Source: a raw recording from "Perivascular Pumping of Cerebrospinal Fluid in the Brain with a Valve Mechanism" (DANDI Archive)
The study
The authors image penetrating branches of the middle cerebral artery by two-photon microscopy in living mice, at two depths (0 and 100 µm), and ask how arterial wall motion could move cerebrospinal fluid along the spaces around these vessels.

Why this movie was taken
It is one of many recordings, collected to follow the vessels while whiskers are stimulated with air puffs, a standard way to study the blood-flow response to neural activity; it was not selected and may be uneventful. The animal is a living female C57BL/6JRj mouse, 87 days old. The plane is the deeper one, 100 µm (from the session name; the stock description says 0 µm). FITC dye is in the blood, so vessel lumens are bright and their width reports diameter; the fluid and tissue are not labelled. One grayscale panel: the round profile near the centre is the penetrating artery in cross-section, with other unnamed vessels around it. Baseline 0 to 30 s, air puffs 30 to 60 s (protocol timing), no stimulus 60 to 89 s. Each of 178 frames averages 57 raw frames (0.5 s), so heartbeat pulsation is not resolved. Fixed contrast, gamma 0.8, enlarged 3x; no motion or bleaching correction. Comb-like edges are a scan artefact. Scale not recorded; the view may be rotated or mirrored.

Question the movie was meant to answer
Does the artery's diameter change over the recording, and if so, when and how relative to the air puffs?

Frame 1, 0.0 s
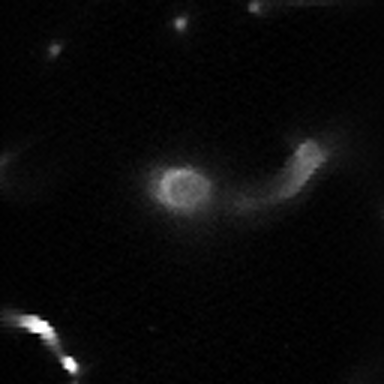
The penetrating artery carries blood from the surface branches of the middle cerebral artery down into the cortex. Its lumen appears here in cross-section, filled with FITC-labelled plasma. Smooth muscle encircling the endothelium sets its diameter, and outside that lies the fluid-filled perivascular space; both are unlabelled and dark. In other work, active neurons and their neighbours release signals such as nitric oxide, prostanoids and potassium that relax this muscle within seconds, while slow spontaneous vasomotion also changes diameter at rest. Air puffs from 30 s test whether this artery dilates, which could push on the surrounding fluid.

At the start of baseline the artery is open and slightly oval, about 1.2 to 1.3 times longer than wide. Its plasma is brightest in a crescent on the side away from the curved vessel. Red cells, which exclude the dye, may leave a plasma-rich layer there, but a layer on one side only could equally come from a tilted artery. The curved vessel fades out of focus toward the artery; it may be a branch, but one plane cannot prove the connection. Small bright spots are probably capillaries crossing the plane. The intensely bright thin vessel in the corner may hold mostly plasma and few red cells. One frame gives a starting calibre, not the muscle's tone.

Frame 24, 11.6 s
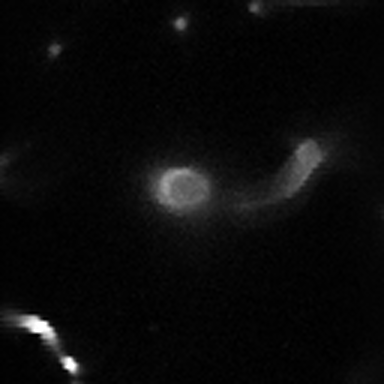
The artery holds its calibre to within about 3% through the first 12 s of rest. Its lumen widens very slightly, by 2 to 3%, around 8 s and loses that within a few seconds, so a trace of vasomotion may be present. Smooth muscle otherwise keeps near-constant tone against the blood pressure, with contraction and wall stretch in balance. This matters because a later dilation must clearly exceed such a small wave before it can be tied to the puffs.

The bright plasma crescent keeps its place on the side away from the curved vessel and its contrast against the core, so the blood's distribution in this plane has not changed. The curved vessel's out-of-focus stretch toward the artery has become slightly fainter while its brighter stretch is little changed. A small shift of the tissue in depth could do this, and the nearby capillaries hold their positions, which argues against a large sideways shift.

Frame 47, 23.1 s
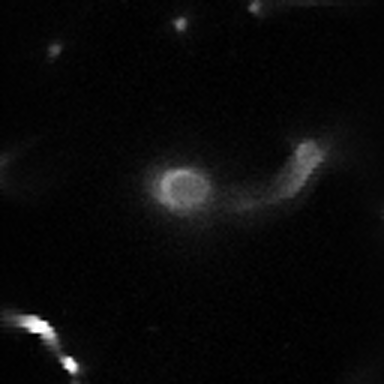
The artery narrows slowly and slightly between 12 and 23 s of rest, losing about 3% of its diameter without any step. A small rise in smooth muscle tone could cause this, as part of a slow vasomotor wave, though a slight drift in depth would look similar. No cycle of 10 s or so stands out, so a large spontaneous oscillation is unlikely here. Rest therefore sets a reference that is steady to a few percent, not perfectly flat.

The plasma rim stays brightest on the side of the artery away from the curved vessel. That persistent asymmetry suggests red cells flow off-centre or the artery runs at a tilt through the plane; one plane cannot separate these.

The curved vessel's brighter stretch is also a few percent slimmer, which fits a weak change of tone shared by two connected arteries. Its faint stretch toward the artery dimmed at about 14 to 17 s and then recovered, so that change was not lasting narrowing; small shifts in tissue depth fit it better.

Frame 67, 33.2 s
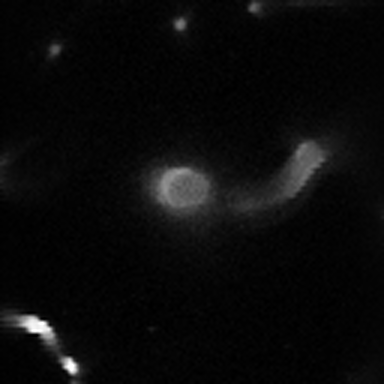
The artery has probably begun to dilate, about 3 s into the air puffs. Its lumen keeps its late-rest width until about 32 s, then grows in two successive half-second steps and is now about 3% wider than a second ago. That is more than the flicker between frames at rest. Smooth muscle therefore seems to be starting to relax, letting blood pressure push the wall outward. In awake mice given 30 s of whisker stimulation, smooth muscle calcium reaches a first low about 2.5 s after onset and penetrating arterioles peak within 5 s (PMC9780254), so the timing fits neurovascular coupling. Puff onset is known only from the protocol.

The curved vessel's brighter stretch has also widened, by roughly 5% in the last half second, and its stretch nearest the artery has brightened. Two vessels filling out together is what relaxation along a connected arterial tree would give. The capillaries do not widen and stay within a fraction of their width of where they were, so there is no jolt. A rise this small still needs the next seconds to confirm it.

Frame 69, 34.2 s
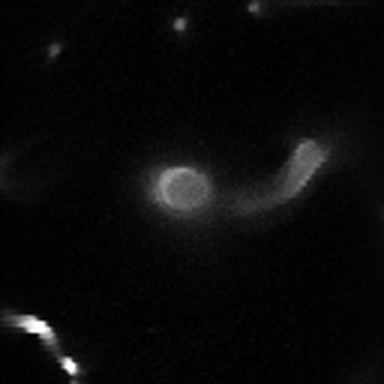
The artery is dilating about 4 s into the puffs. Its lumen is now about 7% wider than at 32.2 s, which adds some 14% to its cross-section, and most of that gain came between 33.2 and 33.7 s. The wall has moved outward most on the side away from the curved vessel and least on the side facing it. Smooth muscle has therefore probably relaxed quickly, and blood pressure has stretched the wall into the perivascular space.

The curved vessel's brighter stretch is about 10% wider over the same two seconds, and its stretch nearest the artery is brighter, so it behaves like a connected arterial branch. Both the outer edge of the lumen and the inner edge of the plasma rim have moved out together, while capillaries keep their width; blur or a brighter dye signal would not do that. Five other recordings from this and two other mice also dilate within half a second of this moment, so the puffs are the likely trigger. Whether the animal acts through sensory cortex alone, or also through a startle or a movement, cannot be told from vessels.

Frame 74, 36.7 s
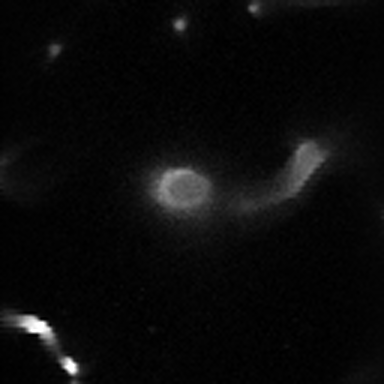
The artery is already narrowing again almost 7 s into the puffs. Its lumen has lost about half of the gain it had at 34.2 s and is now only about 3% wider than just before the dilation. The dilation was therefore a fast rise of about a second followed by a slower return, and it has not held while the puffs go on. Smooth muscle tone is probably recovering as the first burst of relaxing signals fades. In other work, cortical neurons respond most strongly right after whisker stimulation starts and then decline (PMC9780254), which would weaken the drive in this way.

The curved vessel's brighter stretch has slimmed over the same seconds, and its stretch nearest the artery has dimmed slightly. The two vessels thus widen and recover together, as expected for a shared change in tone. One capillary dimmed briefly at about 35.7 s and faint vessels at two borders are a little clearer, so a small depth shift is mixed in. It does not explain a return that proceeds steadily from frame to frame.

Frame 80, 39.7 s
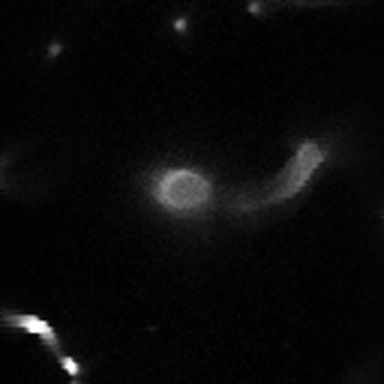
The artery has returned to its resting calibre nearly 10 s into the puffs. Its lumen narrowed steadily by another 3% over these 3 s, so the dilation that began at about 33 s has ended although the puffs continue. Smooth muscle has therefore regained its tone. In awake mice, 30 s of whisker stimulation usually gives an early peak followed by a second, growing dilation that depends on astrocytes (PMC9780254). No such later rise has started here.

The whole response lasted about 6 s, rising in about 1 s and falling over about 5 s. A faster rise than fall is typical of an artery that is released by a brief signal and then contracts back more slowly. The wall drew inward mainly on the side away from the curved vessel, the side that had moved out most.

The curved vessel's brighter stretch is back to its resting width too, and its stretch nearest the artery has faded further. The capillaries stay in place, which leaves shared smooth muscle tone as the simplest explanation for both vessels.

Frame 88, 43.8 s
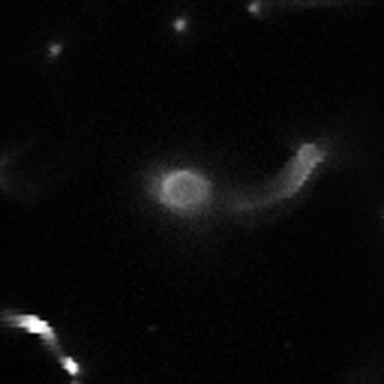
The artery continues to narrow past its resting calibre and is about 4 to 5% below it nearly 14 s into the puffs. The lumen has shrunk steadily since the dilation, and the wall facing away from the curved vessel has drawn in the most. Smooth muscle is therefore probably more contracted than at rest. A constriction that overshoots after dilation is common in cortical arteries; here it happens while the puffs are still being delivered, so it is not simply a rebound at their end.

The curved vessel's brighter stretch is also slimmer, by nearly 10% relative to rest. Narrowing in both vessels supports a shared rise in muscle tone, and a drawn-in wall would leave more room for perivascular fluid.

A slow drift in depth could add to this, because a faint vessel at one border of the field has become clearer. The capillaries stay in place and keep their width, however, so the narrowing is not a general loss of focus. The plasma rim keeps its side and moves inward with the wall.

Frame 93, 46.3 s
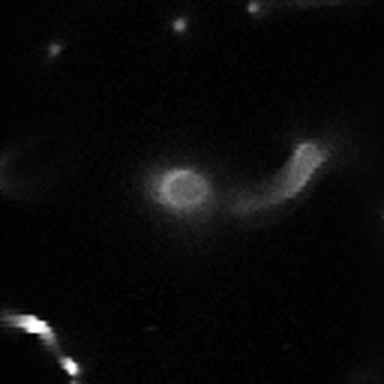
The artery reaches its narrowest point so far, about 7% below rest at 45.8 s, and then starts to dilate again. Its lumen widens by about 4% in the last half second alone, which is far more than its usual flicker. Smooth muscle that had been gaining tone for 10 s has therefore probably relaxed suddenly, more than 16 s into the puffs.

The curved vessel leads slightly: its brighter stretch is already widening at 45.8 s, about half a second before the artery, and its stretch nearest the artery has brightened. Half a second is one frame, so this order is only suggestive, but it would fit a relaxation that starts in a branch and spreads to the trunk.

No known step in the protocol falls here. A fresh response to the continuing puffs is possible. So is a brief movement of the animal, since in other work fidgets and whisking drive much of the spontaneous arterial dilation in head-fixed mice (PMC8802326). The capillaries hold their width, and the tissue shifts only slightly.

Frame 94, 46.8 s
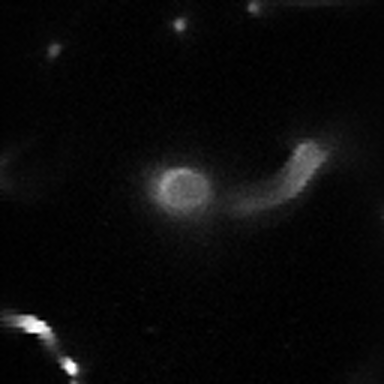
The artery is dilating fast nearly 17 s into the puffs. Its lumen has widened by about 5% in this half second and by about 10% since 45.8 s, which takes it from well below its resting calibre to slightly above it. A change this fast and large means smooth muscle has let go abruptly, so that blood pressure stretches the wall; slow drift could not do it. The wall moves outward mainly on the side away from the curved vessel, and there the perivascular space should be squeezed most.

The curved vessel's brighter stretch is wider again, and its stretch nearest the artery is clearly brighter, as in the first dilation. The two vessels therefore share this event too.

The bright vessel in the corner shifts away from the artery by a small fraction of its width at the same time. Tissue pushed aside by the swelling artery could do this, but so could a slight movement of the animal, which might itself have triggered the dilation. Capillaries keep their size.

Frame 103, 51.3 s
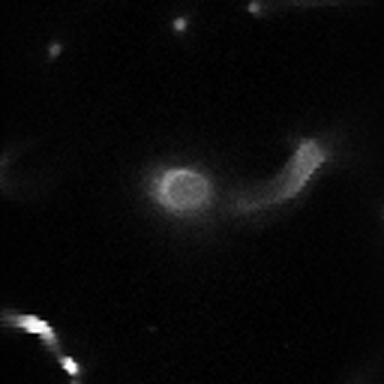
The artery completes a second dilation and is back at its resting calibre 21 s into the puffs. Its lumen peaks between 47.3 and 48.8 s, about 5% wider than at rest and about 13% wider than at its narrowest just before, which is roughly a quarter more cross-section. It then narrows steadily. The rise took about 1 to 2 s and the return is slower, the same shape as the first dilation, so the same process of quick relaxation and slower recovery of smooth muscle tone probably repeats.

The curved vessel widens to about 20% above rest at 47.8 s and then slims, while its stretch nearest the artery brightens and fades in step. Shared relaxation explains this better than a depth shift, because both vessels follow the same time course and the capillaries neither widen nor blur with it.

The gap of about 13 to 14 s from the first dilation would suit slow vasomotion, recurring responses to the puffs or repeated movements; vessel diameter alone cannot separate these.

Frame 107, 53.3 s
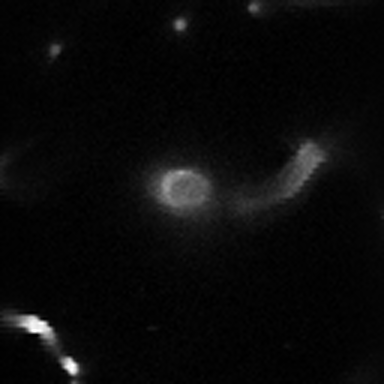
The artery keeps narrowing 23 s into the puffs and is now about 2% below its resting calibre. Its lumen has lost a further 2% in these 2 s, continuing the steady recovery from the second dilation. Smooth muscle is therefore regaining tone, along much the same slow course as after the first dilation, and the puffs are not holding the artery open.

The curved vessel's brighter stretch is slimmer too, about 7% below rest, and its stretch nearest the artery has faded. Its side facing the artery dims while the outer edge holds, so part of its apparent slimming may come from the slope of the vessel through the plane. Because both vessels shrink together and the capillaries stay in place and keep their width, returning muscle tone remains the better explanation.

The artery's outline has not become flatter: its long and short axes shrink in proportion, as expected when a ring of muscle tightens evenly.

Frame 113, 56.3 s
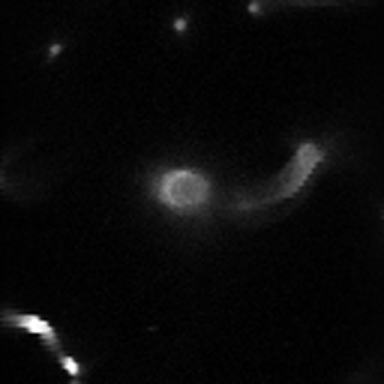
The artery has narrowed to about 6% below its resting calibre 26 s into the puffs. Its lumen shrank steadily by almost 4% over these 3 s, nearly back to the narrow calibre it had just before the second dilation. Smooth muscle tone is therefore probably above its resting level again. Each dilation so far has been followed by a constriction that goes past rest, so the puffs have produced brief openings, not a plateau.

The curved vessel's brighter stretch is about 10% slimmer than at rest, and its stretch nearest the artery has lost the brightness it gained in the dilation. Two vessels contracting together again points to shared muscle tone.

A faint vessel at one border of the field is clearer than at rest, so some drift in depth probably contributes to the narrow outline. The capillaries stay in place. With the wall drawn in, the perivascular space should be slightly wider now than at the peak of the dilation.

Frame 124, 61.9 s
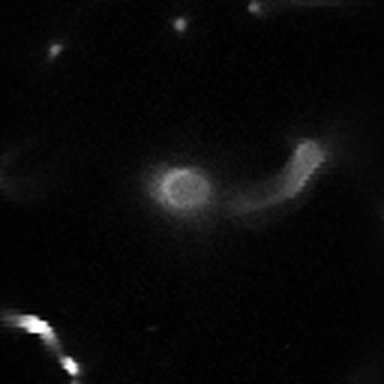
The artery stays constricted to the end of the puffs and then begins a third dilation. Its lumen holds about 6 to 7% below rest until 60.9 s, so smooth muscle tone remains raised for nearly 5 s. In the last second it widens by about 7%, reaching its resting calibre again. The rise starts about 1 s after the nominal end of the puffs.

The curved vessel's brighter stretch widens by nearly 10% in the same second, so both vessels relax together once more.

A response to the puffs stopping is one explanation. In other work, barrel cortex has neurons that respond at stimulus offset, and mice tend to run when whisker stimulation starts and when it stops (PMC9780254); either would relax arteries within a second or two. A recurrence of the same rhythm that gave the second dilation is another, since this one begins about 15 s later. The capillaries stay in place and keep their size. The plasma rim moves outward with the wall and keeps its side.

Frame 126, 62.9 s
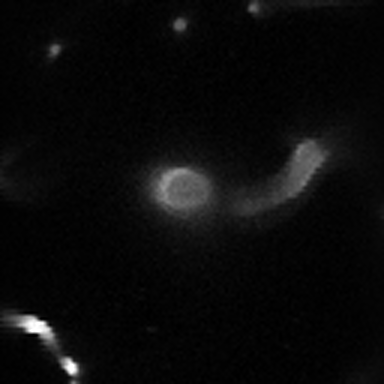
The artery goes on dilating about 3 s after the puffs. Its lumen is now about 11% wider than before this rise and 3% wider than at rest, after two more half-second steps outward. The wall on the side away from the curved vessel has moved the most, as in the two earlier dilations, and the opposite wall has not moved inward, so this is growth and not a sideways shift. Smooth muscle has probably relaxed again within about 2 s.

The curved vessel's brighter stretch is about 16% wider than at rest and its stretch nearest the artery is markedly brighter. Both repeat what they did in the earlier dilations, which strengthens the view that this is a branch sharing the artery's tone.

One capillary has dimmed by about a third in place, so the tissue has also shifted a little in depth. That may blur the exact size of the gain. It cannot produce it, because the second dilation was as large with hardly any such dimming.

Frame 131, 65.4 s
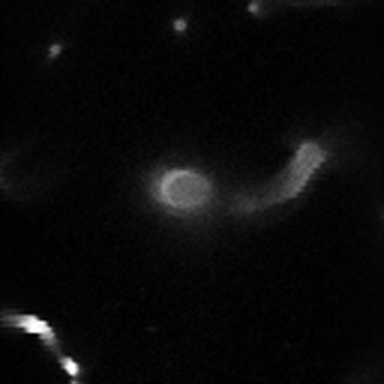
The artery reaches the peak of its third dilation at about 63.4 s, 4% wider than at rest, and is narrowing again 5 s after the puffs. Its lumen is now about 1% below rest. The rise took about 2 s and half of the gain is nearly gone within 3 s, so this dilation fades a little faster than the earlier ones. Smooth muscle is regaining tone with no stimulus present.

The curved vessel's brighter stretch slims by about 10% over the same seconds, so the two vessels again recover together. Its stretch nearest the artery stays somewhat brighter than it was before the rise and fades more slowly, which probably reflects a depth shift added to the change in tone. The capillary that had dimmed is regaining its brightness, which also shows the tissue settling back.

Three dilations with the same quick rise and slow fall now look like a repeated arterial response. Only the first follows closely on a known event, the start of the puffs.

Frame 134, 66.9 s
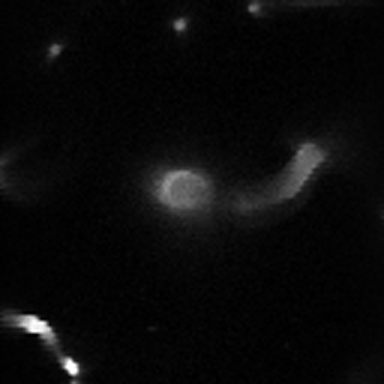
The artery is narrowing nearly 7 s after the puffs and is about 5% below its resting calibre. It lost almost 4% in these last 1.5 s, so recovery from the third dilation is now passing rest, as it did after the first two. Smooth muscle tone is therefore probably rising above its resting level once more, and no further dilation has started.

The curved vessel's brighter stretch is also slimmer and close to its resting width, while its stretch nearest the artery is still a little brighter than at rest.

Vessels at two borders of the field have become clearer, one of them abruptly by about a third within a second. A shift in depth has therefore happened here and may have hurried the last step of narrowing. The slow decline since 63.4 s began well before it, so the depth shift does not explain the whole change. The plasma rim keeps about the same thickness and its place on the side away from the curved vessel.

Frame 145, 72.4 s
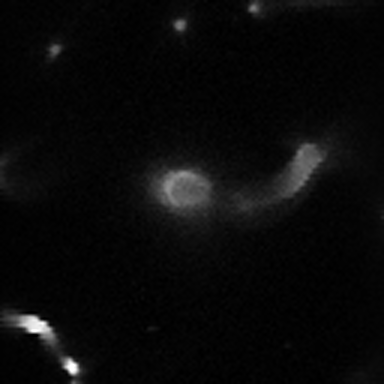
The artery settles into a constricted state 12 s after the puffs, about 7% narrower than at rest. Its lumen shrank by another 2% over these 5.5 s, slowly and without a new dilation. Smooth muscle is therefore probably holding more tone than before the puffs, and the wall has drawn in most on the side away from the curved vessel, the side that moves most in each dilation.

The curved vessel's brighter stretch is only a few percent below its resting width, and its stretch nearest the artery has faded to about its resting brightness. The two vessels no longer match as well as they did during the dilations.

That mismatch, and border vessels that stay clearer than at rest, suggest a lasting drift in depth that samples a slightly different level of a tilted artery. Raised tone and drift probably both contribute to the narrow lumen; the capillaries stay in place, which excludes only a sideways movement.

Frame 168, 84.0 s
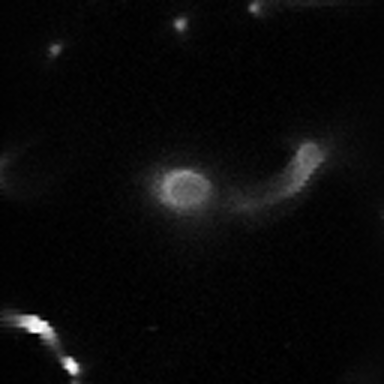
The artery reaches its narrowest calibre of the recording at about 76 s, 9% below rest, and then begins a slow recovery. By 84 s it is still about 6% below rest, 24 s after the puffs. Smooth muscle tone is probably at its highest near 76 s and easing afterwards. No fourth dilation occurs, although 13 to 15 s separated the earlier ones, so a regular rhythm that simply continues is unlikely.

The curved vessel's brighter stretch stays a few percent below its resting width throughout, without a clear low at 76 s. Faint vessels at the field borders remain changed from rest, one clearer and one dimmer. Slow drift in depth therefore accounts for part of the artery's narrowing, and the share due to muscle tone cannot be measured from one plane.

The plasma rim keeps about the same thickness and side, and the capillaries stay in place. With the wall nearly still, there is little to drive perivascular fluid here beyond the heartbeat pulsation averaged out in this recording.

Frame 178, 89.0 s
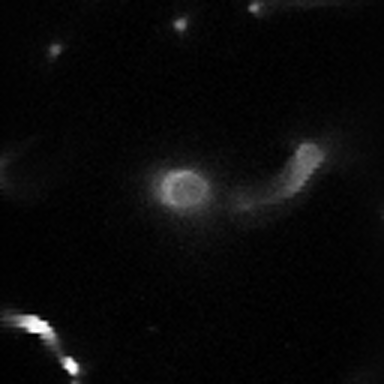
The artery ends the recording about 6% narrower than at rest, 29 s after the puffs, and hardly changes over the last 5 s. Its smooth muscle is probably still holding slightly more tone than before stimulation. The curved vessel's brighter stretch has returned to about its resting width, however, and one faint vessel at the field border is still about 9% dimmer than at rest, so some of the artery's lasting narrowness may be a drift in depth.

The plasma rim stays on the side away from the curved vessel, with the core displaced toward that vessel. It held this side while the artery widened and narrowed by up to 16%, so the asymmetry does not depend on muscle tone; off-centre red-cell flow or a tilted artery still fits.

In other work, single-whisker stimulation widened penetrating arterioles by about 8% on average (PMC8270975). The three dilations here, 6 to 13% above the calibre just before each, are of that order. Heartbeat pulsation remains untested.

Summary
The penetrating artery feeds blood down into the cortex, and smooth muscle tone, working against blood pressure, sets its calibre. Whisker-evoked neural activity can relax this muscle, and the moving wall could then push fluid in the unlabelled perivascular space. Here the FITC-filled lumen stayed within about 3% of its mean through rest (0 to 30 s). It then dilated three times. The first rise began at about 32.5 s and peaked at 33.7 to 34.2 s, 6% above its level just before. The second began at 46 s and peaked at 47.3 to 48.8 s, 13% above the trough before it. The third began at 61.3 s, just after the puffs, and peaked at 63.4 s, 11% above its trough. Each rose in 1 to 2 s and fell over 5 to 10 s, passing below the resting calibre. The artery was narrowest at about 76 s, 9% below rest, and ended 6% below. The curved vessel widened with it by 13 to 20%, so it is probably a connected arterial branch. Capillaries did not widen. Small depth shifts also occurred and blur exact sizes, but they do not explain the dilations.

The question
Yes, the diameter changes clearly. The first dilation is probably a response to the puffs: it starts about 2.5 to 3 s after their nominal onset, and five other recordings from this mouse and two others reach half of their rise at the same time (33.0 to 33.7 s). It is not sustained; by 39.7 s the artery is back at rest with the puffs still on. The second dilation, during the puffs, has no counterpart at that time in every recording, so it may be a repeated response, a movement or vasomotion. The third has a counterpart in all six recordings, but with half-rise times from 59.0 to 62.0 s, two of them before the nominal end of the puffs. An offset response or movement at offset fits only loosely. In awake mice, whisker stimulation prompts running at its onset and offset, and muscle calcium has an early and a late drop (PMC9780254). Behaviour was not recorded here, puff timing comes only from the protocol, and heartbeat pulsation is averaged out. The narrow calibre at the end could be raised tone, slow depth drift or both; the other recordings end within about 3% of rest.

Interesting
1. The wall moves mainly on the side away from the curved vessel in all three dilations, and hardly at all on the side facing it. The bright plasma rim sits on the same moving side. The artery may be tethered near a branch, or tilted in the plane. I am fairly sure of the asymmetry but not its cause. A z-stack plus a label for the wall and the perivascular space would separate these.

2. The dilations rise fast and fall slowly, and each falls below rest. In simulations, slow dilations of this kind exchange perivascular fluid with the surface space far more than heartbeat pulsations do (PMC7441569). Imaging tracer in the space during such events, with the animal's movement recorded, would test this. My confidence in the shape is high; the effect on fluid is not visible here.

3. The intensely bright thin vessel keeps a dimmer stretch between two bright segments in all the frames shown. It may be a capillary carrying mostly plasma, with a local narrowing or a dip out of the plane. The pattern is clear, but the explanation is a guess. Line scans for red-cell flux, a z-stack and a pericyte label would help.

